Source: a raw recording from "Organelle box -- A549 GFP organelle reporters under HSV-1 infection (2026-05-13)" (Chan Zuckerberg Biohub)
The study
Live A549 human lung adenocarcinoma cells, each well carrying one of eight GFP-tagged organelle markers, were left uninfected or infected with mCherry-tagged herpes simplex virus 1 (HSV-1) at MOI 3 and imaged on a spinning-disk confocal.

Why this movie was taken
It is one of 15 infected fields from well B4 with the VPS35 marker; 9 uninfected fields from well A4 are the control. The collection records organelles, cell shape, virus signal and nuclei together; this field was not chosen for what it shows. Four panels of one field: top left, GFP-VPS35 (retromer / endosomes), a maximum projection that may not span the cells' whole depth; top right, label-free phase, one plane; bottom left, virus mCherry, a reporter of infected cells, one plane; bottom right, Hoechst (DNA), one plane. Eight frames, every 3 h, from 0 to 21 h after virus was added; 0.352 µm per pixel. Fluorescence is shown at fixed contrast with gamma 0.7, and the brightest parts can saturate. Bleaching, drift and focus are uncorrected. Cells can move, divide or detach unseen between frames. Fields of one well may overlap and are not independent replicates.

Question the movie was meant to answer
Over 21 h after HSV-1 is added, do virus signal, VPS35-GFP, cell shape and nuclear DNA stain change, and if so when and in which cells?

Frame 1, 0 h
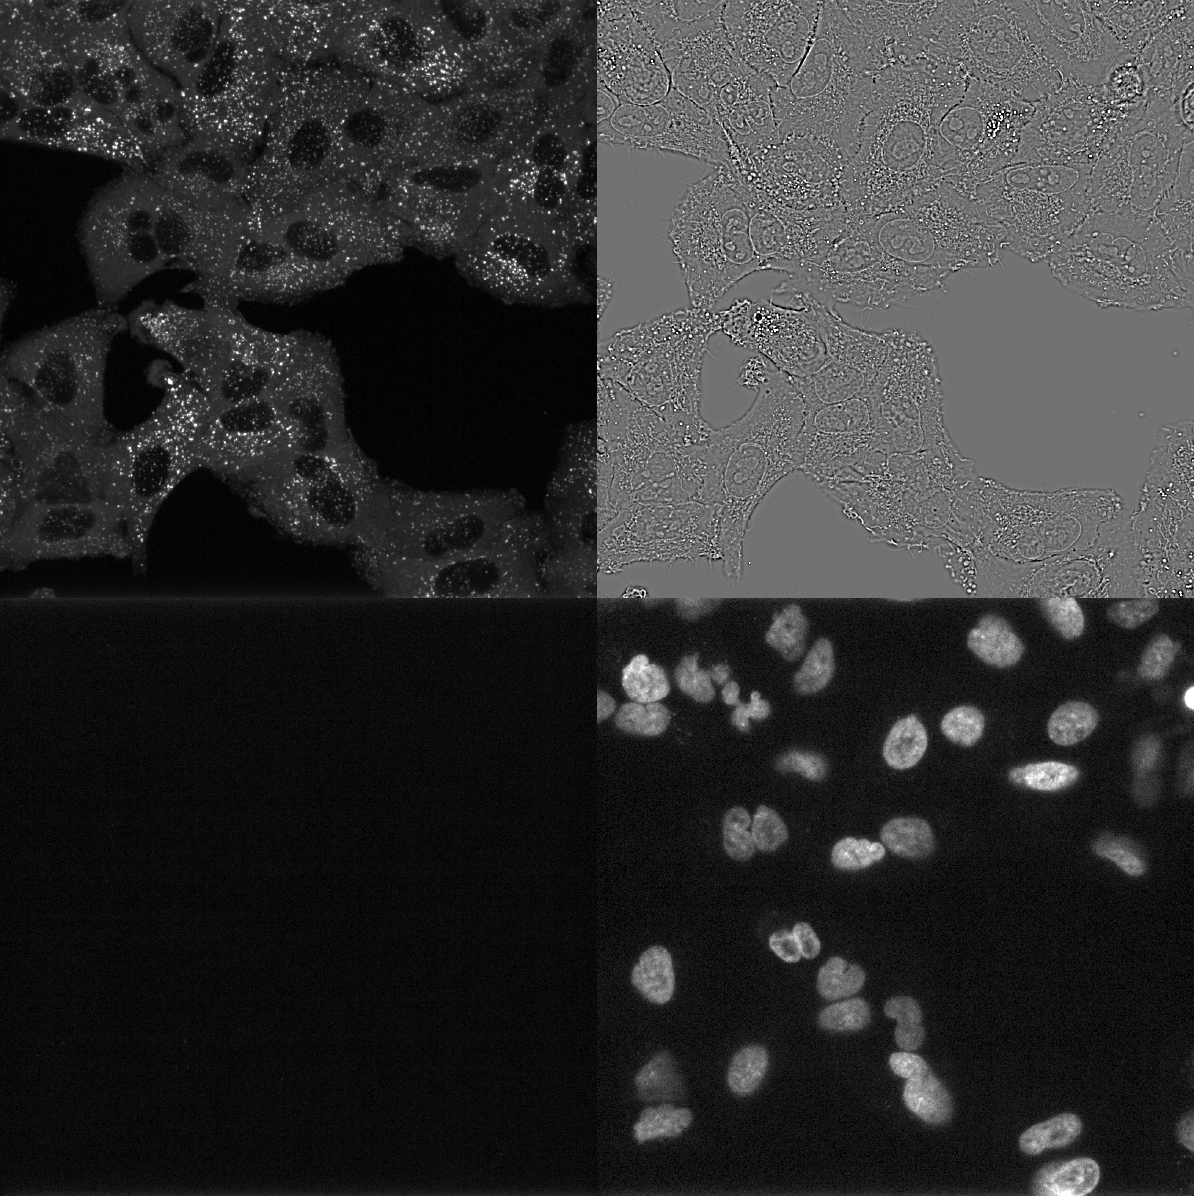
These A549 cells form a patchy epithelial sheet, and each one sorts membrane cargo through endosomes. VPS35 is the core scaffold of retromer, which cycles between the cytosol and endosomal membranes and helps return receptors to the Golgi or the plasma membrane. That exchange explains the pattern here: GFP-VPS35 sits in many discrete cytoplasmic puncta, probably endosomes, over a dimmer cytosolic haze, and is largely excluded from nuclei. Some cells hold dense groups of puncta beside the nucleus while others have few, so the population varies before any visible infection.

HSV-1 is known to deliver its genome to the nucleus, express genes in a cascade, replicate DNA there and remodel chromatin, then use host membranes for envelopment and egress. The experiment asks whether retromer endosomes, cell shape and DNA organisation change as that programme proceeds.

At 0 h no cell has detectable mCherry, as expected before viral gene expression; this does not exclude virus already bound or entering. Most cells are flat, spread and in contact, with visible nucleoli and textured Hoechst-stained chromatin. Several nuclei are already lobed, paired or fragmented, and a few cells are rounded, so such features alone cannot later be credited to the virus.

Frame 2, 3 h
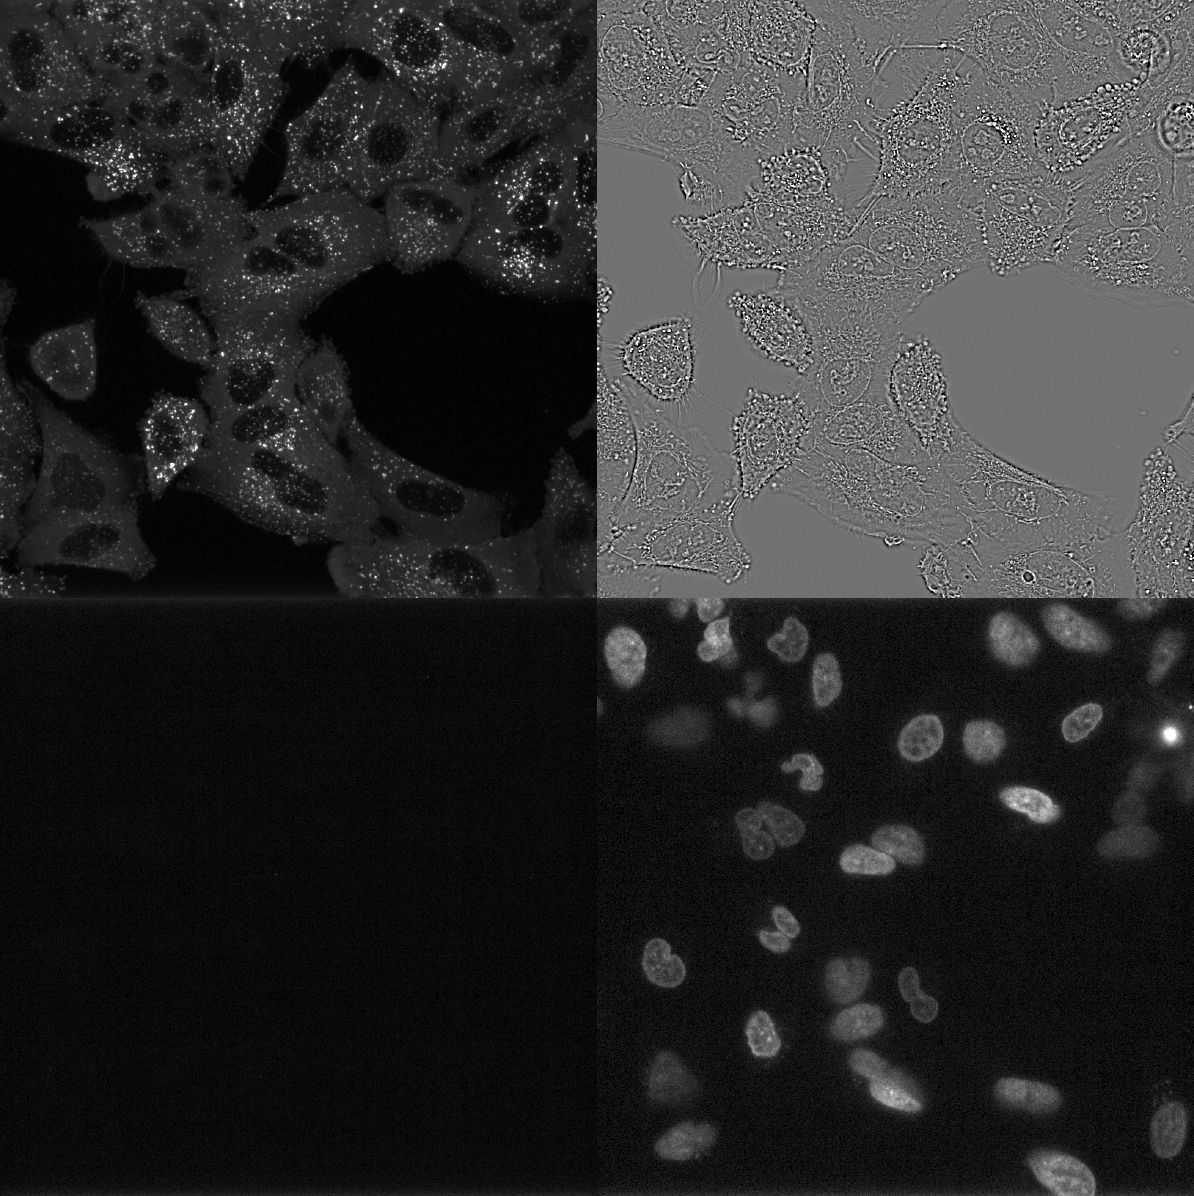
Some cells are pulling out of the sheet before any reporter appears. Several once-spread cells around the inner gap have become compact, spiky and partly or wholly detached from neighbours, some trailing thin processes, probably retraction fibres. Gaps have also opened in the upper sheet, so adhesions and actomyosin tension have probably changed. Uninfected fields show no such group of contracted cells over the same 3 h; their sheets spread slightly instead, so handling alone is an unlikely cause.

The compact cells tend to share a nuclear change: their Hoechst stain is often dimmer inside, with a sharper rim and a few bright spots, while many flat neighbours keep evenly textured nuclei. HSV-1 is known to round cells and push host chromatin outward, so this could be early infection. A contracted cell is also taller, however, and a single plane cutting its nucleus mid-height could sharpen the rim.

mCherry remains undetectable, which cannot rule out early viral expression. VPS35 puncta have thinned a little, from about 65 to 56 per 1,000 µm² of cell, more than in uninfected fields. Cells differ, though: one compact cell has dense bright puncta, another mostly haze with few, and contraction alone could crowd or hide endosomes in the projection.

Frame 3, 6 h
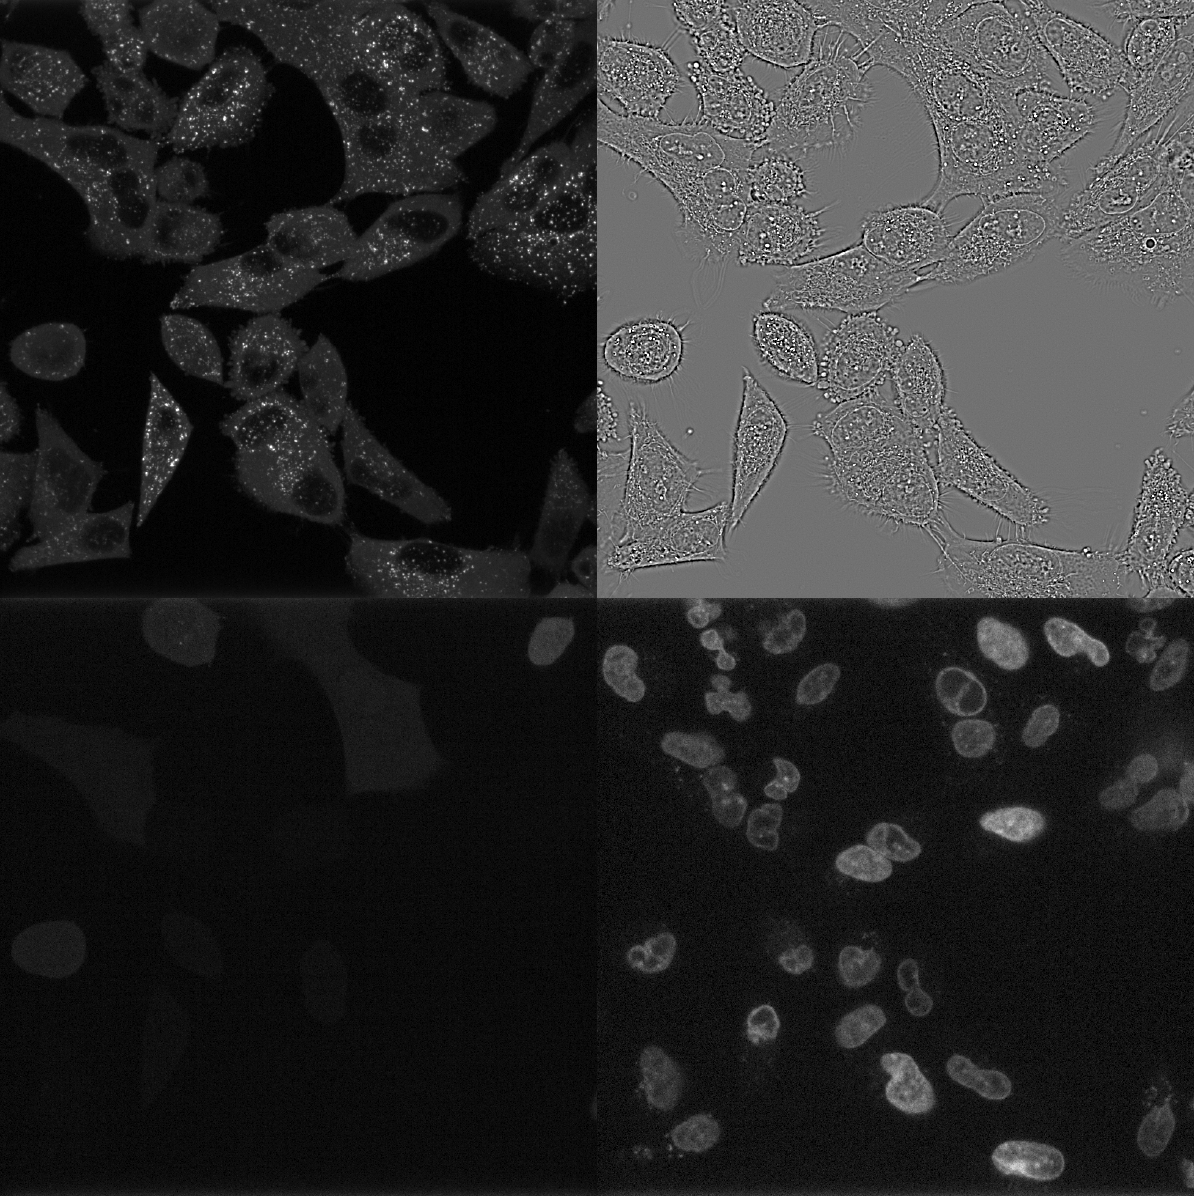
Infection now becomes visible as several cells accumulate weak mCherry, spread through cytoplasm and nucleus as a diffuse pool, which probably reports viral gene expression rather than individual virions. One upper cell already has faint specks over its nucleus. Onset is uneven: the detached round cell is among the brightest, while three cells already compact at 3 h are only faintly positive. Their early contraction therefore probably preceded detectable reporter, though other retracted cells remain negative.

In the positive, still-spread upper cell, one nucleus has Hoechst stain confined to a rim and a septum around two dark compartments. These are probably viral replication compartments displacing host chromatin; nuclear height in a contracted cell cannot easily explain this one. The faintly positive triangular cell's nucleus has also hollowed, whereas a bright, evenly textured nucleus persists in a negative neighbour.

Contraction is now general: cells cover about 61% of the field, down from 74% at 3 h, while uninfected sheets keep expanding. Spiky margins probably mark retraction fibres. VPS35 puncta keep thinning across the field, to about 50 per 1,000 µm², with no matching loss in uninfected fields. The loss does not follow mCherry cell by cell: the round cell stays hazy, but the spread positive cell keeps many puncta.

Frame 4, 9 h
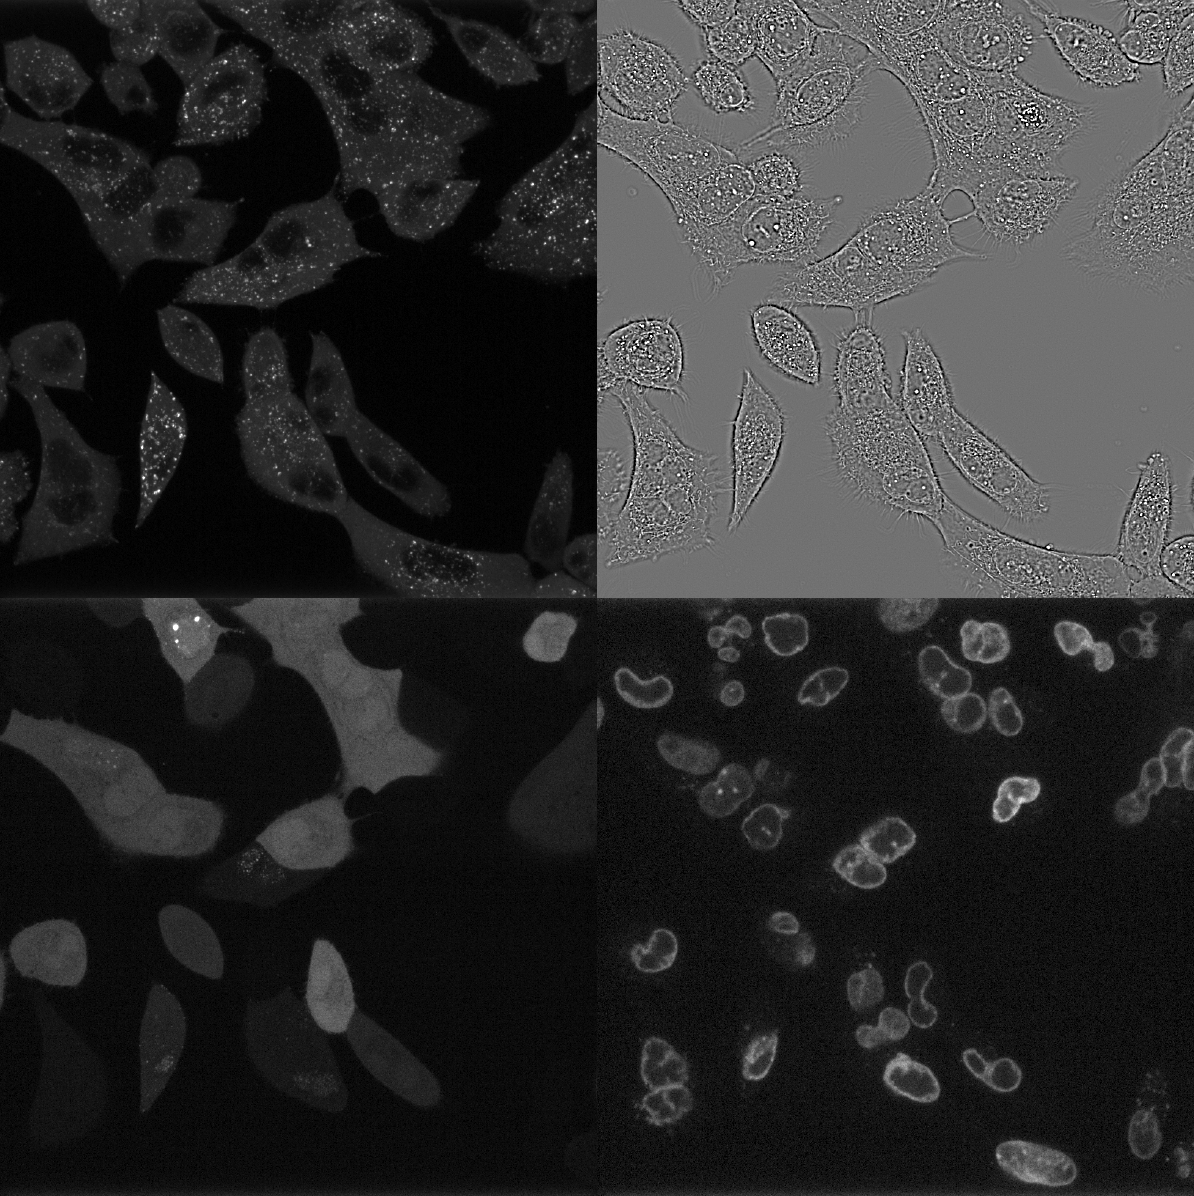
Viral gene expression has risen sharply and spread through the population. Cells faintly positive at 6 h now hold much more mCherry, and others are newly detectable, but neighbours still differ greatly. Such stagger is known: reporter onset can differ by more than 3 h between cells infected together (PMC5671993). The spread upper cell also concentrates some reporter in its nuclei.

Reporter foci are now clear, and most lie in nuclei. One bright cell has a few large foci just inside the chromatin rim of its hollowed nucleus, while three dim cells carry clustered fine specks within theirs. These are probably viral protein assemblies forming in the chromatin-poor interior; the tagged protein is not specified.

Hoechst-stained chromatin is now confined to the rim in many nuclei, consistent with expanding replication compartments; uninfected nuclei do not hollow this way. One dumbbell nucleus, evenly textured at 6 h, hollowed while its cell became only weakly positive. The bright nucleus in the still-negative neighbour has become lobed and patchy, so chromatin change may precede detectable reporter.

Shape change is not simply progressive rounding: one compact cell re-spread while turning positive. VPS35 puncta now hold about 15% of the cells' GFP, against 20% at 0 h and a steady 21–22% in uninfected fields. They look finer in several cells, including the reporter-negative cell at the lower edge, so retromer is probably leaving endosomes in infected wells.

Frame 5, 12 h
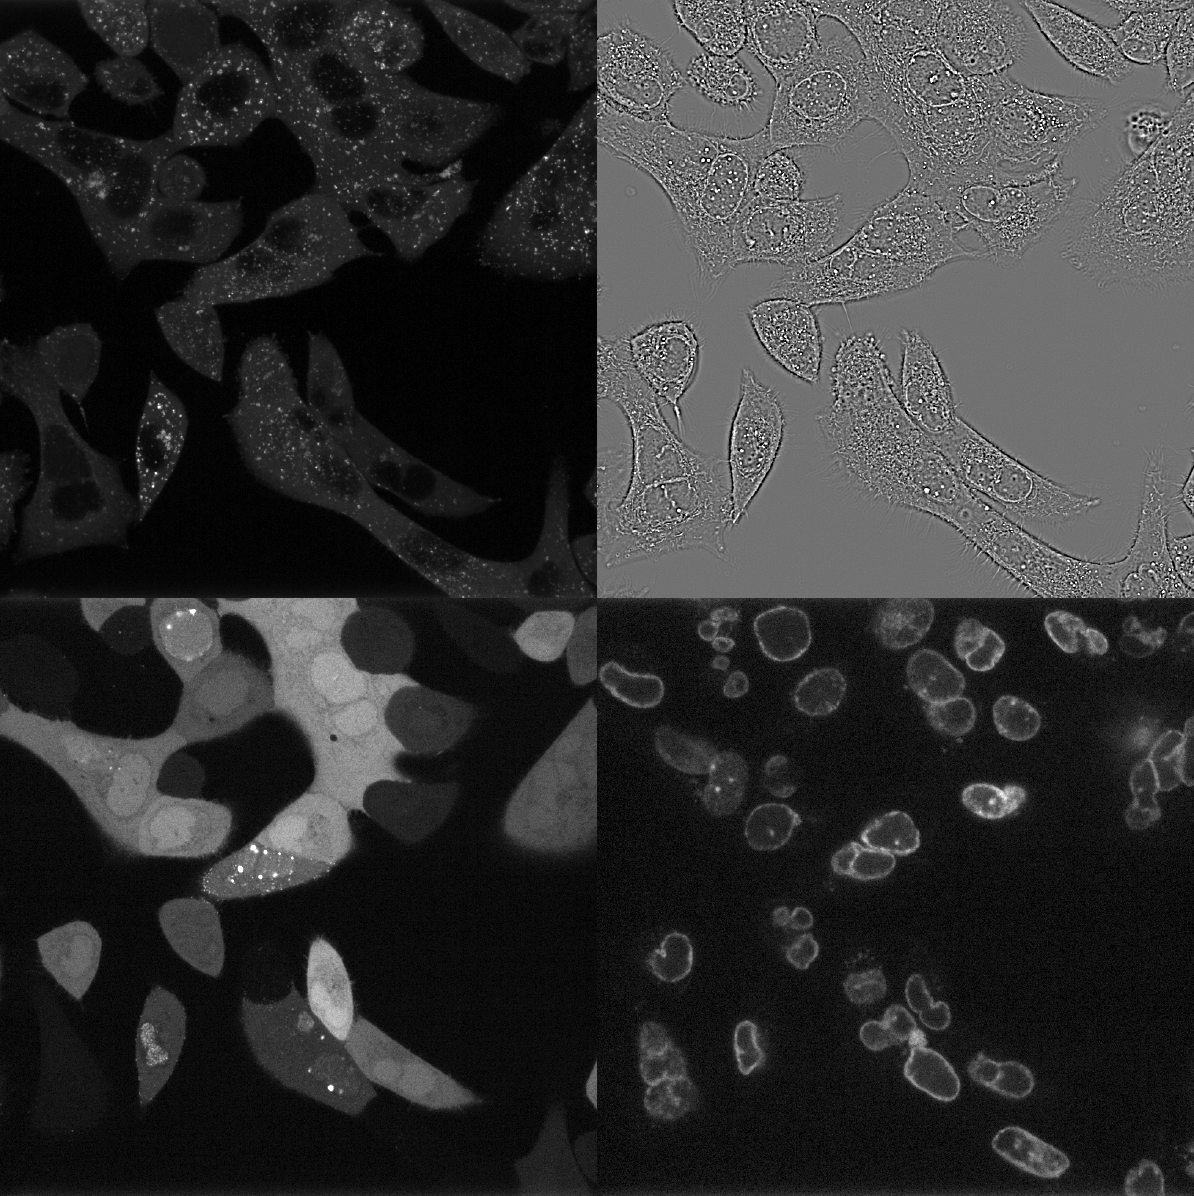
Infection is now advancing inside the nucleus as well as across the population. In most strongly positive cells, diffuse mCherry has become brighter in the nucleus than in the cytoplasm, filling interiors where Hoechst is sparse. Viral products are therefore probably accumulating in expanding replication compartments, and several nuclei look larger and rounder.

Nuclear foci have grown. In the spindle cell the specks have become a dense granular mass inside the chromatin rim, while the cell below the bright central one now carries large foci at its nuclear rim plus fine specks near its edge. Nuclear assembly followed by egress could explain this, but particles cannot be tracked across 3 h.

The formerly negative cell with the lobed bright nucleus is now weakly positive with a clearer chromatin rim, and the lower-edge nucleus has hollowed with little or no reporter above background, so chromatin change can precede clear mCherry.

Several cells have re-spread and regained contacts, though the sheet still covers only about 57% of the field while uninfected sheets fill in. VPS35 puncta stay sparser than in uninfected cells, and one positive cell has gathered its puncta into a cluster beside the nucleus. In other HSV-1-infected cells, early endosomes gather beside the nucleus as late gene expression begins (PMC7948757).

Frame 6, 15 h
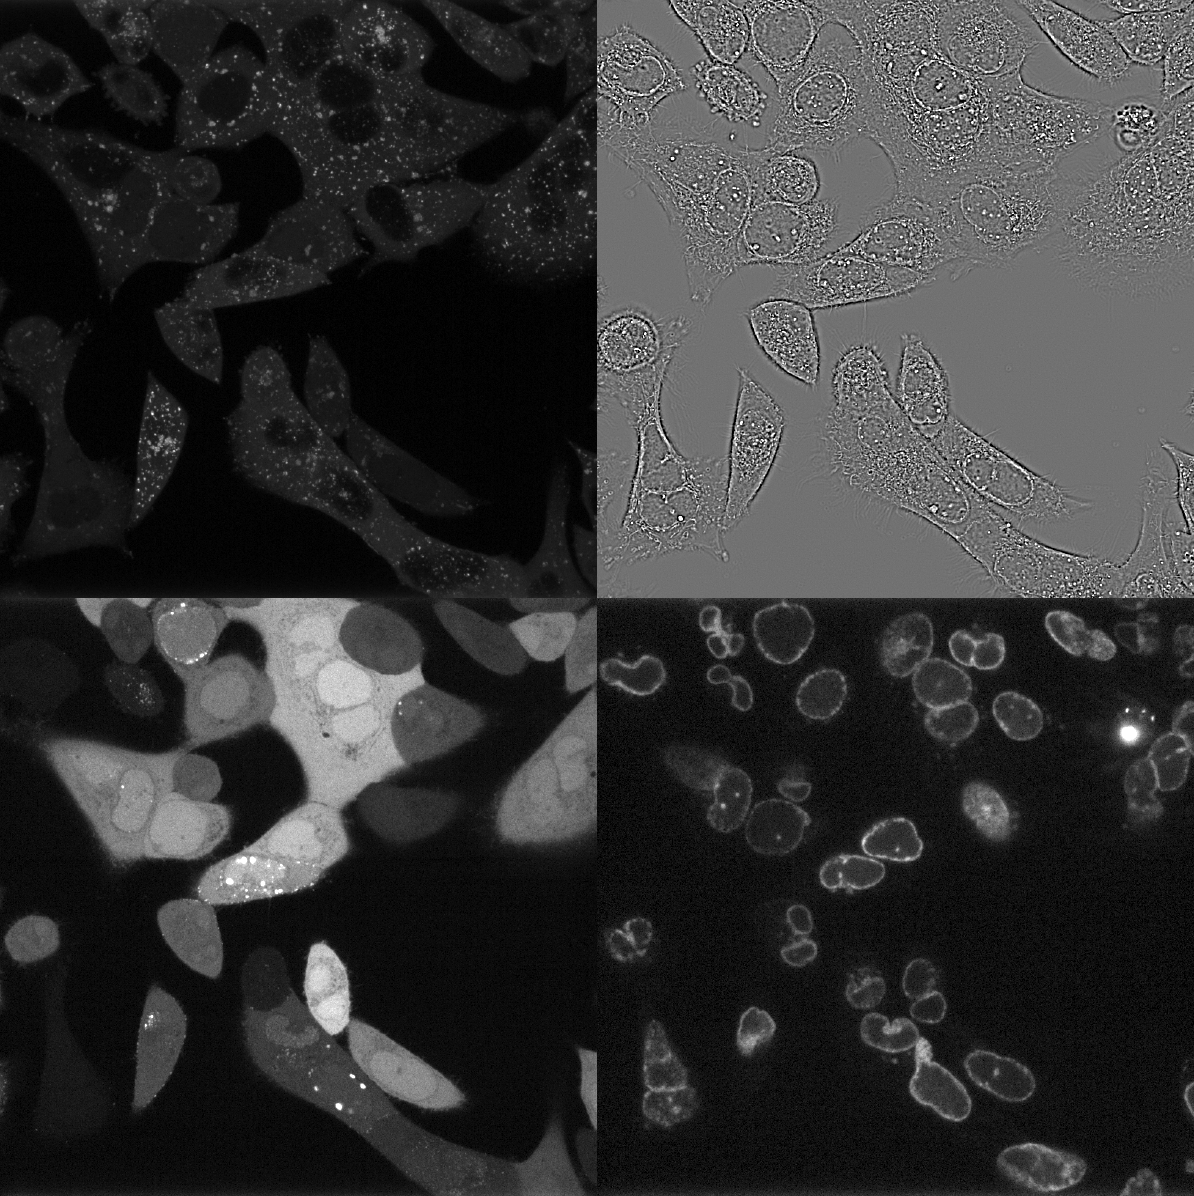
Infection is entering a later phase in the strongly positive cells, where mCherry keeps rising and fills the nuclei so evenly that they stand out sharply from the cytoplasm. Viral products therefore probably still accumulate in chromatin-poor interiors.

Reporter foci are also rearranging. The upper cell's large nuclear foci have given way to more foci beading its chromatin rim, and the cell below the bright central one has more, larger foci in its nucleus and near its edge. The spindle cell has lost its granular nuclear mass, keeping a small cluster while its diffuse signal rose. Egress, disassembly or a shifted plane could explain this.

Onset continues: a small contracted upper cell gains specks, and the lower-edge cell that hollowed earlier turns weakly positive. The lobed nucleus is now evenly grainy, which a change of focal plane could explain.

A condensed, intensely Hoechst-stained body without detectable mCherry is probably a dead or dying cell; a similar body lay nearby at 0 and 3 h, before any reporter, so virus need not be its cause.

VPS35 puncta are coarsening as they thin: several positive cells now hold a few large clumps beside the nucleus, puncta look larger in the bright multinucleate cell, and its lower neighbour has few. Uninfected cells keep scattered fine puncta.

